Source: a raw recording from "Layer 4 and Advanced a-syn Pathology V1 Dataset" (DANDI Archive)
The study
Alpha-synuclein preformed fibrils, which seed Lewy-like aggregates as in Parkinson's disease, were injected into mouse primary visual cortex (V1). Neuronal calcium was then imaged in vivo, in layer 4 at 3-6 months and, in Thy1-jRGECO1a mice, at an advanced stage (11-13 months).

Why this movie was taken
It is a visual stimulation run (labelled DG, read as drifting gratings) in live Thy1-jRGECO1a mouse 1167, 11 months after injection. The file does not say whether this mouse got fibrils or was a control, and stimulus times are not stored. Two-photon imaging shows jRGECO1a, a red calcium indicator in excitatory neurons that brightens when they fire; it does not label aggregates. Left: fluorescence, fixed contrast. Right: rise above each pixel's 30th percentile in this clip (dF/F), black 0% to white +49%; fine speckle is noise, embossed edges are motion. The clip is 59.6 s from a longer run: 150 frames, 0.4 s apart, each averaging four raw frames (10 Hz), rigidly aligned and smoothed in time and space, so brief events are blurred. No bleaching correction. Scale not recorded; the view may be rotated or mirrored.

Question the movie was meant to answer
Which parts of this field, if any, change in calcium signal during the run, when, and are changes shared or separate?

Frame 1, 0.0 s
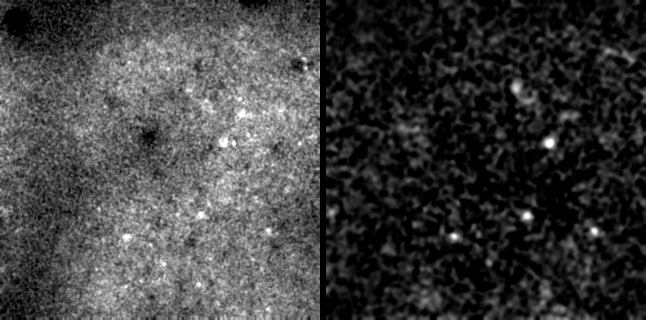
This is a patch of excitatory neurons and their neuropil, the dense mesh of dendrites and axons, in the visual cortex of a live mouse. When a neuron fires, calcium enters through voltage-gated channels and binds jRGECO1a, which brightens quickly; in V1 of Thy1-jRGECO1a lines the signal halves in about 110-180 ms after a visual response (PMC6181368, anaesthetised mice). In healthy V1, drifting gratings drive neurons according to their preferred orientation and direction, so neighbours often respond at different times, while running or arousal can raise many together. The study asks whether advanced alpha-synuclein pathology alters this activity; this mouse's treatment is unknown, and so is whether a grating is on now.

At the start, activity is sparse. Four compact structures sit well above their own baselines, and each matches a bright point in the raw fluorescence. The one right of centre seems to enclose a small dark centre, so it is probably a soma whose nucleus excludes indicator; the others may be small somata or dendrites cut in cross-section. A fainter spot with a curved rim could be another soma. Other bright points, including one just beside that first soma, show little rise; they may be autofluorescent, or indicator held in lysosomes, which is known in these lines (PMC6181368). The surrounding neuropil stays near baseline, and the dark patches are probably vessels or their shadows. Whether the four share a drive needs later frames.

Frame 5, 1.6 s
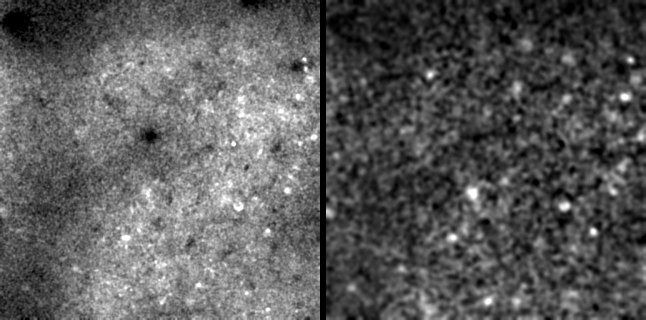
The neurons and neuropil shift from a few separate signals to a broader, shared rise. The four initially bright structures split up: two, including the probable soma right of centre, fade stepwise and are near baseline by 1.2 s, while the other two stay raised, so a single common drive no longer fits. From 1.2 s other sites brighten, including one with a tapering tail, perhaps a dendrite, and a ring that looks like a soma with an indicator-free nucleus. The mesh between them then lifts over most of the field, to about 12% above its baseline by 1.6 s.

Shared synaptic input, from a grating or a rise in arousal, could depolarise many dendrites and axons at once while recruiting only some somata. Spots come and go in raw fluorescence too, as they would if resting cells are too dim to see. The bright point beside the faded soma stays, and the small dark spots, nuclei or vessels, keep their contrast, so a shift in depth isn't needed to explain the changes and firing is the better reading.

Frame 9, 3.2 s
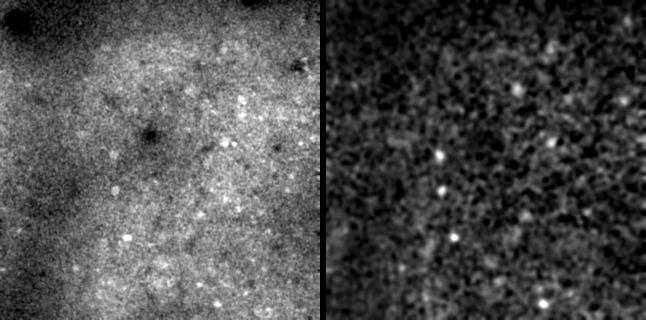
The neuropil's shared rise crests at about 2.0-2.4 s, some 16% above baseline, and has fallen about halfway back by 3.2 s. A wave of synaptic input shared across the field fits; in V1, neuropil signals are known to be coherent over at least 200 µm (PMC5519560).

The compact structures don't follow that time course. The ring-shaped probable soma loses more than half its signal above the mesh by 2.0 s and nearly all of it by 2.4 s, as calcium clearance would allow. The soma right of centre that faded at the start brightens again in the same place: it is rising at 2.0 s, peaks at 2.4-2.8 s and then weakens. So this is one cell firing again, not a new structure. Two neighbours rise from 2.8 to 3.2 s as the neuropil falls; one shows a faint ring in raw fluorescence, so it is probably a soma. One structure stays raised throughout.

Staggered firing of differently tuned neurons would explain this. The small dark spots do look softer near 3.2 s, but not beyond noise, so slight movement can't be excluded but needn't be invoked.

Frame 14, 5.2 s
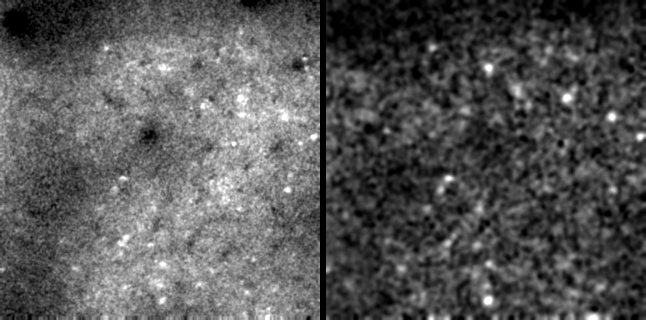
The active-looking population turns over in part, through staggered exchanges. The soma right of centre fades by 4.0 s, and others bright at 3.2 s weaken over the same period. A long-lasting bright point dims gradually from about 4.0 s while an oblique pair beside it strengthens. A lower-central structure that was bright at the start builds again to a peak at 4.0 s. Another in the upper field, bright at 2.0 s and fainter at 3.2 s, returns from 3.6 s and stays raised. Several more sites come up from 4.4 s and two at 5.2 s, while one upper structure persists throughout. The neuropil dips only to about 7% above baseline at 3.6-4.0 s, then climbs broadly to 11% by 5.2 s.

Differently tuned neurons could hand over activity like this as synaptic drive returns. Several sites recur where they were bright before, which favours repeated firing of the same cells over tissue passing through the focal plane. One spot gains a tail and a partial ring forms at another, so neighbouring processes may join in, or slight movement may add to the change.

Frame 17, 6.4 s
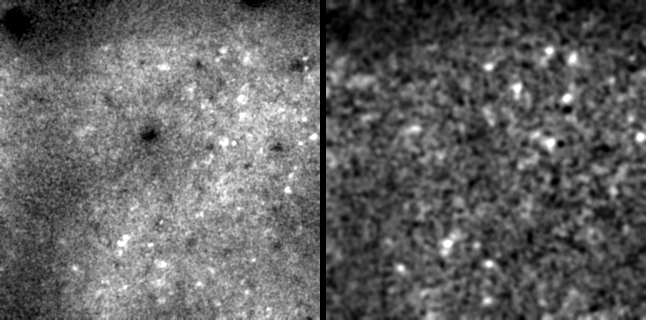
The turnover continues structure by structure on top of a raised and rising neuropil. The mesh sits 11-12% above baseline through 6.0 s and reaches about 14% by 6.4 s, so shared drive is building while the compact sites keep their own timing. Two neighbouring sites in the upper field rise together from 5.6 s and peak around 6.0 s. The partial ring shrinks to a spot at 5.6 s and is gone by 6.0 s, and a site near the lower edge fades between 6.0 and 6.4 s. A few sites stay raised throughout.

The oblique cluster in the lower field is a good candidate for calcium entry. Its raw spots were already present at 5.2 s, and its signal builds over successive frames, as repeated firing could produce; the lobe it gains by 6.4 s may be a neighbour joining in. The soma beside the persistent point right of centre lights up again at 6.4 s in its old place, about 4 s after its last rise. The point next to it stays bright, so the same cell probably fired again rather than drifting into focus.

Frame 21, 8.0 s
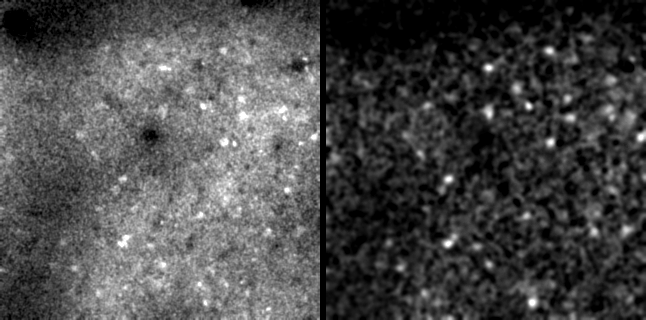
The neuropil's shared rise crests at about 6.8-7.2 s, some 16% above baseline, then falls to roughly half that by 8.0 s. A wave of synaptic input could do this. A change in overall brightness is unlikely, because fixed bright puncta don't brighten in proportion to the mesh.

Two central cells follow this wave. The soma beside the persistent point broadens into a triangle with a faint oblique tail at 6.8-7.2 s, perhaps a dendritic branch or a neighbour active with it, then shrinks to a spot. Below it, the lower-central structure that peaked at 4.0 s rises again from 6.4 s, peaks at 6.8-7.2 s and fades over the next 0.8 s, as a calcium transient would.

Other sites change separately. One faint streak becomes a compact spot with a tail at 7.6 s, and an upper spot stretches into a streak, then separates into two points by 8.0 s. Neighbouring cells or processes firing in turn could do this; slight local movement can't be excluded.

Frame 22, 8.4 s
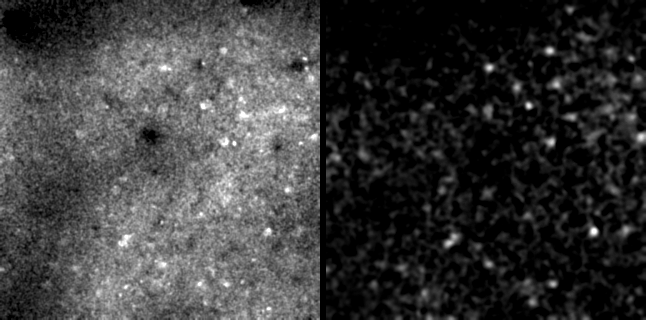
The neuropil's signal sinks further across the field, from about 7% to 3% above baseline, as shared synaptic drive fades. The small dark spots, nuclei or vessels, keep the same contrast, so the fall doesn't come with a visible change of focus.

Against that fall, a structure in the lower right becomes the brightest site there. It sits where one of the four opening signals was, was already rising at 8.0 s and brightens in place, which fits calcium entering the same soma or dendrite again, independently of the mesh. A second site comes up near the lower edge.

Two bright structures, one left of centre and one at the lower edge, lose about half their signal. Both had been bright only since about 7.6 s, so these look like short transients clearing, at a speed the indicator can follow. The soma beside the persistent point and the oblique cluster also dim, while several upper sites hold, so the changes remain separate from site to site.

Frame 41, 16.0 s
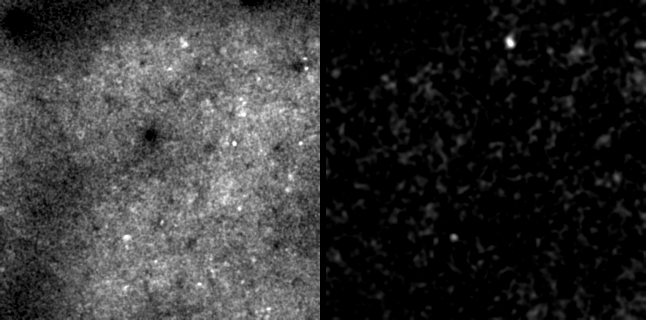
The tissue goes quiet, then rises together once more. The neuropil falls to its lowest level yet at about 11.2-12.0 s, lifts across almost the whole field to a crest near 14.4 s, then drops again by 16.0 s. Shared synaptic drive or arousal could do this; the shadowed margins follow, as they would if they lie over the same mesh.

One lower-central structure works against that trend: it peaks at 10.0 s, dims at 10.8 s and peaks again in the same place at 11.6-12.0 s, when the mesh is quietest. Renewed calcium entry into one cell or dendrite fits best. The lower-right structure holds to 10.0 s, fades by 11.2 s and returns in place at 12.8-13.6 s, so it too fires more than once. Right of centre, a ring-like soma is up from 12.8 to 14.0 s, strongest at 13.2 s. The soma beside the persistent point rises weakly near 11.6 s and clearly at 14.4-15.2 s, keeping up its visits every 3-5 s.

A ring-like probable soma at the lower edge is bright at 14.4-15.2 s, and a two-lobed upper structure at 15.6-16.0 s. Each lasts about a second, as a burst of firing would.

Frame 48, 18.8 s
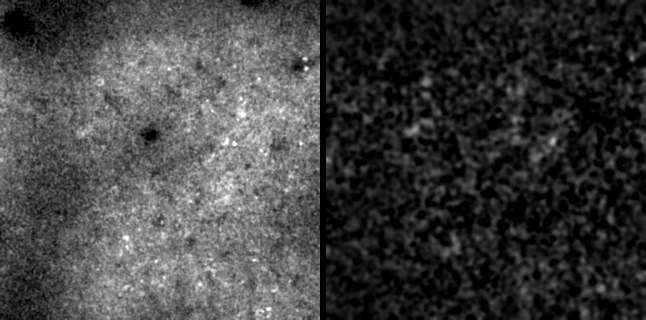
The neuropil reaches a trough at 16.0-16.4 s, then climbs together to a crest at 18.8 s, more gradually than the earlier waves. Shared synaptic drive or arousal would fit, and the shadowed upper margin rises too.

Individual cells keep their own timing. The two-lobed upper structure dims in place through 16.4 s and is nearly gone by 16.8 s, as falling calcium would look. Right of centre, the ring that was bright near 13.2 s, probably a soma with an indicator-free nucleus, returns at 16.8 s while the mesh is still low, is strongest at 17.2-17.6 s and fades stepwise by 18.8 s. It comes back in the same place about 4 s after its last peak, so repeated firing of one cell fits better than refocusing.

As the mesh crests, an oblique patch left of that ring brightens at 18.8 s. Its upper end is the soma beside the persistent point, rising once more about 4 s after its last event, and a neighbouring site rises weakly with it. These cells may share an input that repeats every few seconds.

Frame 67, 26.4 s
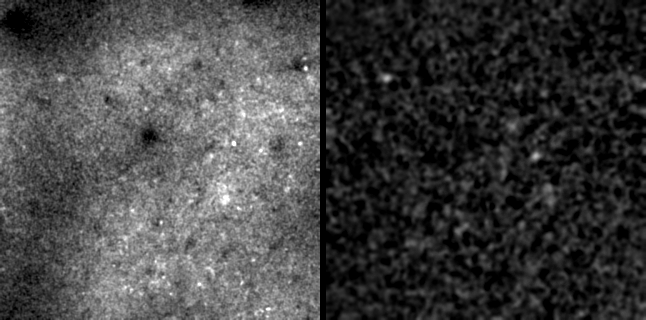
The neuropil cycles again while compact structures keep their own timing. The mesh dips at 20.4 s, crests at 22.0-22.4 s, dips at 23.2 s and climbs to a slightly higher crest near 26.0 s. Shared synaptic drive would explain this, and the shadowed margins follow.

The oblique patch of 18.8 s now resolves into three fixed sites in a row. The upper one is the soma beside the persistent point, whose nucleus shows as a dark centre at 22.8 s. All three are up at 22.4 s, the middle one is strong at 24.0 s, the lower one at 25.2 s and the middle one again by 26.4 s. Because one is a soma, neighbouring cells firing in different combinations are more likely than a single process. The soma has now risen near 2.8, 6.8, 11.6, 14.8, 19.2 and 22.8 s, roughly every 4 s. A repeating stimulus would do that, but its times aren't known.

At 24.0 s, several lower-field sites brighten; one lasts past 25.2 s and is gone by 26.4 s. An upper-left site strengthens in place from 25.2 s, peaks at 26.0 s and then weakens, a good candidate for calcium entry.

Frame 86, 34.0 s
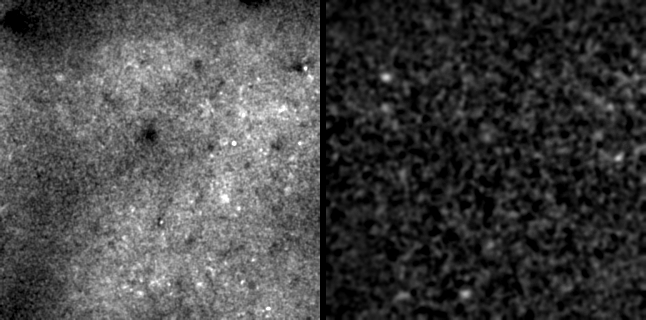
The compact sites fall nearly silent together, then some of the same ones return. An upper-left site dips by 27.6 s, when a neighbour beside it flares instead, then is strong in place at 28.0-29.2 s; the neuropil around it is also lifted at 28.8 s, so local drive may be shared there. By 30.4 s it and almost every other site are at baseline, and it returns at the same place by 33.6-34.0 s. Repeated calcium entry into one soma or dendrite fits. A site at the upper margin also vanishes and reappears by 32.8 s.

The row right of centre keeps its three positions. The middle site is brightest at 26.8-27.2 s, the lower one rises at 28.4 s, and at 31.2-31.6 s all three are raised with a faint link between them while the mesh is low. By 32.8 s the row is almost gone. The upper member is the recurring soma, so these are probably neighbouring cells sharing input, with a process perhaps running between them.

The neuropil dips at 27.6 s and 32.4 s and lifts broadly by 34.0 s, with new sites at the right and lower edge.

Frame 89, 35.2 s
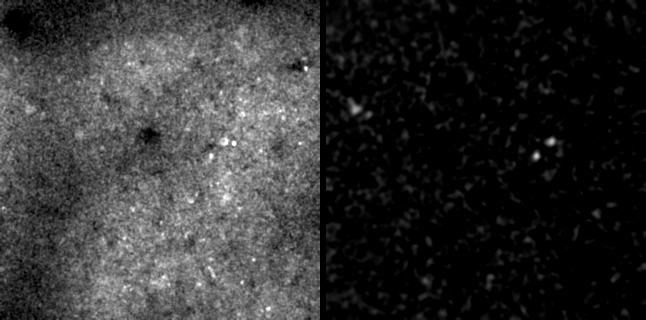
A pair of neighbouring cells right of centre brightens while the neuropil falls away, so their signal isn't just a share of the shared wave. The upper one, the soma beside the persistent point, rises first, at 34.4 s, and is strongest at 34.8 s, about 4 s after its rise at 31.2 s; its dark centre, an indicator-free nucleus, is clear. The lower one, the middle site of the row described earlier, builds alongside it and still holds at 35.2 s as the soma dims. Both brighten in place while the persistent point beside them barely changes, so calcium entry is by far the better reading. Their overlapping but offset courses suggest two neighbours sharing an input.

Elsewhere, the upper-left and lower-edge sites are lost by 34.4 s, before the mesh drops, and a far-left site seen briefly near 19.6 s returns from 34.8 s. Turnover is therefore partly a fixed set of cells taking turns.

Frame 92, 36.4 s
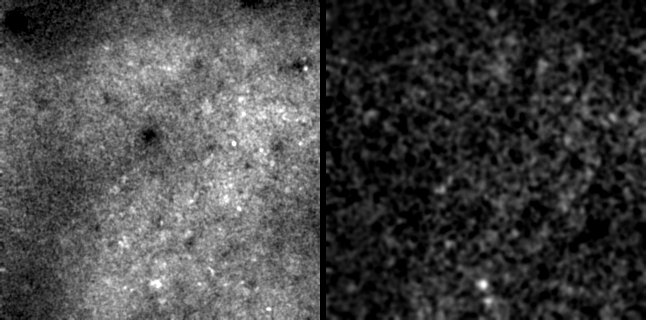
The neuropil starts another shared rise just after the pair right of centre goes quiet. Both members of the pair lose most of their signal together between 35.2 and 35.6 s, while the mesh is at its lowest. By 36.0 s the soma and its neighbour have faded from raw fluorescence, though the persistent point beside them remains. A loss within half a second is what falling calcium would look like with this indicator in Thy1 lines, and a resting cell can be too dim to see, so the pair need not have left focus.

The mesh then lifts at 36.0 s and more strongly by 36.4 s, again including the shadowed margins, as shared synaptic drive or arousal could do. Near the lower edge, a compact structure and a fainter neighbour come up from 36.0 s and strengthen in place, well above the mesh. Raw traces were already there at 35.2 s, so calcium entry is plausible. The far-left site fades as the mesh rises, so it doesn't share the wave.

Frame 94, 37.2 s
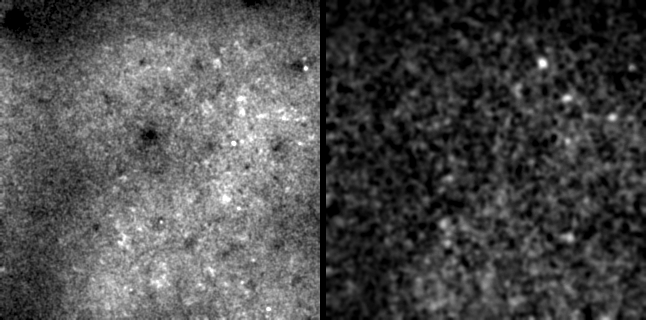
Activity passes from the lower edge to the upper field while the neuropil stays moderately raised and still climbs slightly, so these compact structures don't simply follow the mesh. Two upper sites come up together at 36.8 s, one of them where a site was bright for much of the first 8 s. By 37.2 s the higher one is still strong and the other has dimmed a little. A third strengthens toward the right margin, at a place that has been active several times before, most recently faintly at 36.0 s. All three brighten in place, so firing is likely; they could share a drive, but their time courses differ.

The lower-edge structure holds through 36.8 s, then loses its signal by 37.2 s, as calcium clearing after firing would allow. In the lower right, a short streak builds stepwise, perhaps a small soma or a dendrite. The small dark spots keep their contrast, so there is no sign that the plane of focus has changed.

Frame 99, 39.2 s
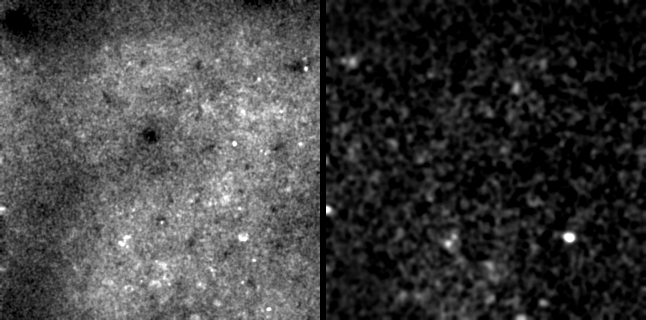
The neuropil reaches its largest lift since 7 s, about 10% at 38.4 s, and then falls. One structure in the lower right becomes strongly active-looking during that fall, so its signal is its own. It sits where the short streak was at 37.2 s: that signal fades by 38.0 s, returns weakly at 38.4 s and is bright and compact at 38.8-39.2 s. Renewed calcium entry into one small soma or dendrite fits. A neighbour that peaks at 38.4 s is gone by 39.2 s.

The upper pair fades by 38.0 s. The site near the right margin peaks around 37.6 s and is lost by 38.4 s. Two sites in the left half of the lower field flare at 37.6 s and fade over 0.8 s, as a calcium transient could. A far-left edge site then builds from 38.4 s, and a lower-left cluster from 38.8 s, so turnover remains local rather than shared. Differently tuned neurons taking turns would look like this. The recurring soma beside the persistent point stays quiet, so it does not answer in every one of its roughly 4 s turns.

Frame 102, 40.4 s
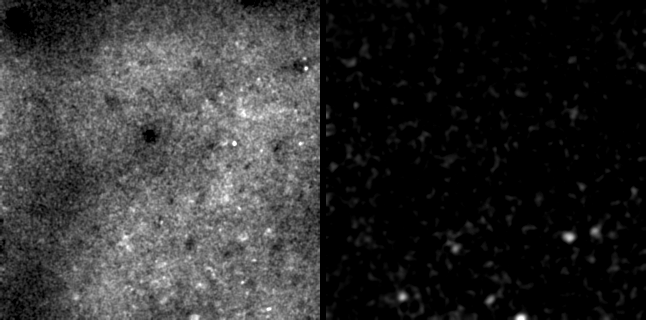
The neuropil keeps sinking to one of its quietest levels in the clip, as fading synaptic drive would allow. Small dark spots, nuclei or vessels, show the same contrast as before, so the fall needn't involve a change in depth.

Several lower-field structures escape that fall. The lower-right one is strongest at about 40.0 s and then dims in place by 40.4 s, as declining calcium could look. A neighbour beside it rises from 40.0 s, at the place that was bright at the start and again at 8-10 s, so it is probably the same cell firing again. A lower-left site builds from 39.6 s, and a lower-edge site strengthens and stays bright; calcium entry is likely in both.

The far-left edge site is gone by 40.0 s, and the lower-left cluster fades while its strongest point shifts, perhaps as neighbours fire in turn. Local firing therefore continues in a few cells while the surrounding mesh is quiet.

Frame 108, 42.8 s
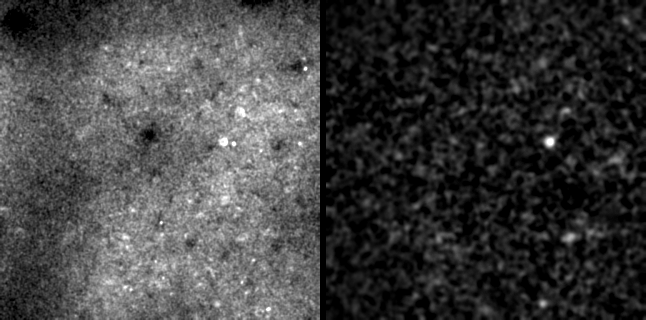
The neuropil leaves its trough and begins another shared rise, from 42.0 s, that covers most of the field by 42.4-42.8 s. The shadowed margins rise with it; shared synaptic drive or arousal could do this.

The lower-field sites had already gone, one at a time, before the mesh moved: the lower-left site by 40.8 s, the lower-edge one dimming at 41.2 s and gone by 41.6 s, and the neighbour of the lower-right structure only after 41.6 s. These staggered losses look like firing ending separately in each cell. The lower-right structure faded by 41.2 s but is modestly back at about the same place from 42.4 s, consistent with renewed calcium entry.

The strongest change is the small round soma beside the persistent point right of centre. After only a weak rise near 40.4 s, it comes up at 42.4 s and is far above the mesh by 42.8 s, about 8 s after its strong event at 34.8 s, while the point beside it barely changes. It has brightened in exactly this place many times, so firing is much more likely than a cell entering focus.

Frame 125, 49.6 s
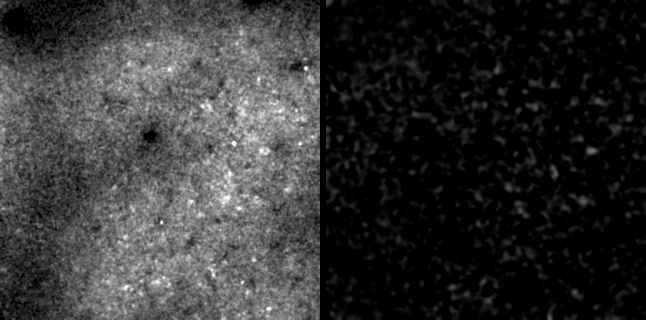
The field produces its most widespread co-activation of compact sites in this interval, then falls almost silent. The neuropil rises and falls modestly until 46.8 s. At 48.0-48.8 s it is broadly raised, and about half a dozen compact sites stand far above it, including two in the upper field and two close pairs right of centre. By 49.6 s nearly all are at baseline and the mesh is low. A burst of shared synaptic drive or arousal could recruit somata and dendrites like this, and a drop within 0.8 s fits calcium clearance.

Recruitment isn't uniform. The upper of the two upper sites rises first, faintly at 47.2 s; it is the place of the two-lobed structure seen at 16.0 s. One right-hand site, the ring active near 13.2 and 17.2 s, recurs in place at 45.2 s, 48.0-49.2 s and weakly at 49.6 s. The round soma of 42.8 s fades by 44.4 s, returns fully at 46.4-47.2 s, again about 4 s after its last event, and is quiet by 48.4 s. It fired ahead of the burst rather than missing it through loss of focus.

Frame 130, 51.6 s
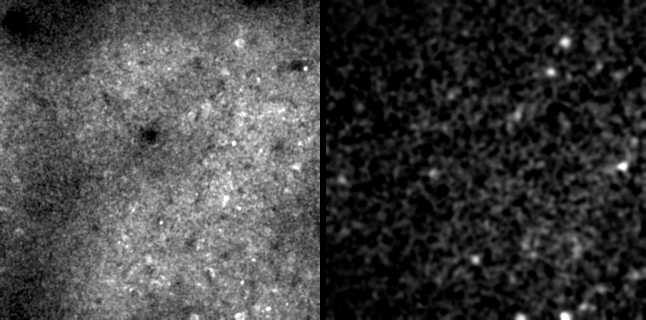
The field leaves its near-silence through a gradual recovery of the neuropil, then several compact sites join together. The mesh lifts stepwise from 50.0 s and is highest at 51.6 s, about 6% above baseline in the lower right but only about 2% in the upper left. That unevenness favours synaptic drive over a simple brightness change.

The recruits start almost together. Two upper sites, a lower-field site, two at the lower edge and one near the right margin all begin to build around 51.2 s and are much stronger by 51.6 s. The right-margin site brightens where it was active in the first seconds, so it is probably the same cell. This short build-up in place suits calcium entry under a shared input. A site upper left of centre is raised only at 50.4-50.8 s, before the others.

The soma beside the persistent central point shows as a faint ring near 50.4 s and then fades. Its timing, about 4 s after the last strong event, suggests a weak response of the same cell.

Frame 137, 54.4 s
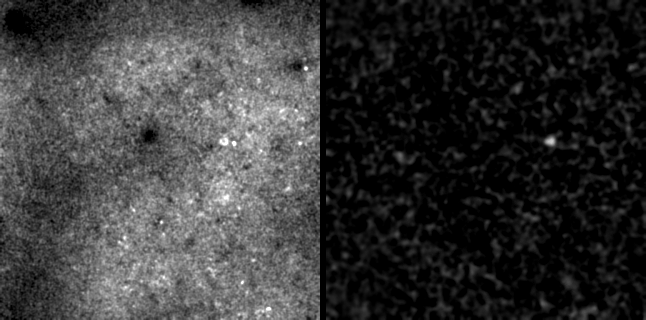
The co-active group now winds down site by site, in place, as calcium clearance would look. The neighbour of the higher upper site is already dimming at 52.0 s, and the lower-field site is nearly gone by 52.4 s. The higher site peaks at 52.0 s and fades stepwise through 53.2 s. The right-margin site also peaks at 52.0 s and loses more than half its signal over about 1.2 s, which suggests firing that ended gradually. The neuropil has fallen by 52.4 s, so shared drive probably ended too.

A small cluster of three sites right of centre then rises from 53.2 s with a modest mesh lift and is nearly gone by 54.0 s. One of them is the ring active near 49 s, and the brief course fits a short burst of firing.

At 54.4 s, with the mesh falling, the soma beside the persistent point returns almost alone. It has fired repeatedly in this place, and the 4 s spacing holds: after its weak rise at 50.4 s, this is its next turn. Independent firing of a small soma is therefore the best explanation.

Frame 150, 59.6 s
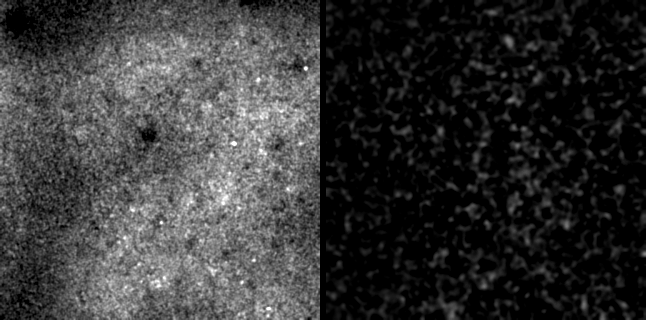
The soma beside the persistent point outlasts the neuropil, peaking at 54.8 s and holding its place at 55.2 s while the mesh sinks to its lowest level in the clip. It is gone by 56.0 s, yet the persistent point stays sharp. Independent calcium entry into one small soma fits best: a resting cell can be too dim to see, so falling calcium alone could erase it. A last, weak rise follows near 58.8 s, again about 4 s later.

The mesh then recovers modestly, with an oblique patch at 56.0 s where the lower sites of the row below the soma lie, and a loose cluster lower down at 56.8 s. The clearest event is a site toward the right margin, active several times before, which rises to a peak at 57.6 s and fades by 58.0 s. At 58.0 s one compact site near the cluster, another near the right margin and one at far left are raised. Shared drive may recruit a few dendrites or somata. By 58.8 s these have faded while a lower-edge site appears separately; by 59.6 s it too is gone.

The clip ends quiet, with shared neuropil waves and separate local signals. Some cells recur on a regular schedule, but without stimulus times none can be tied to a grating, or to pathology.

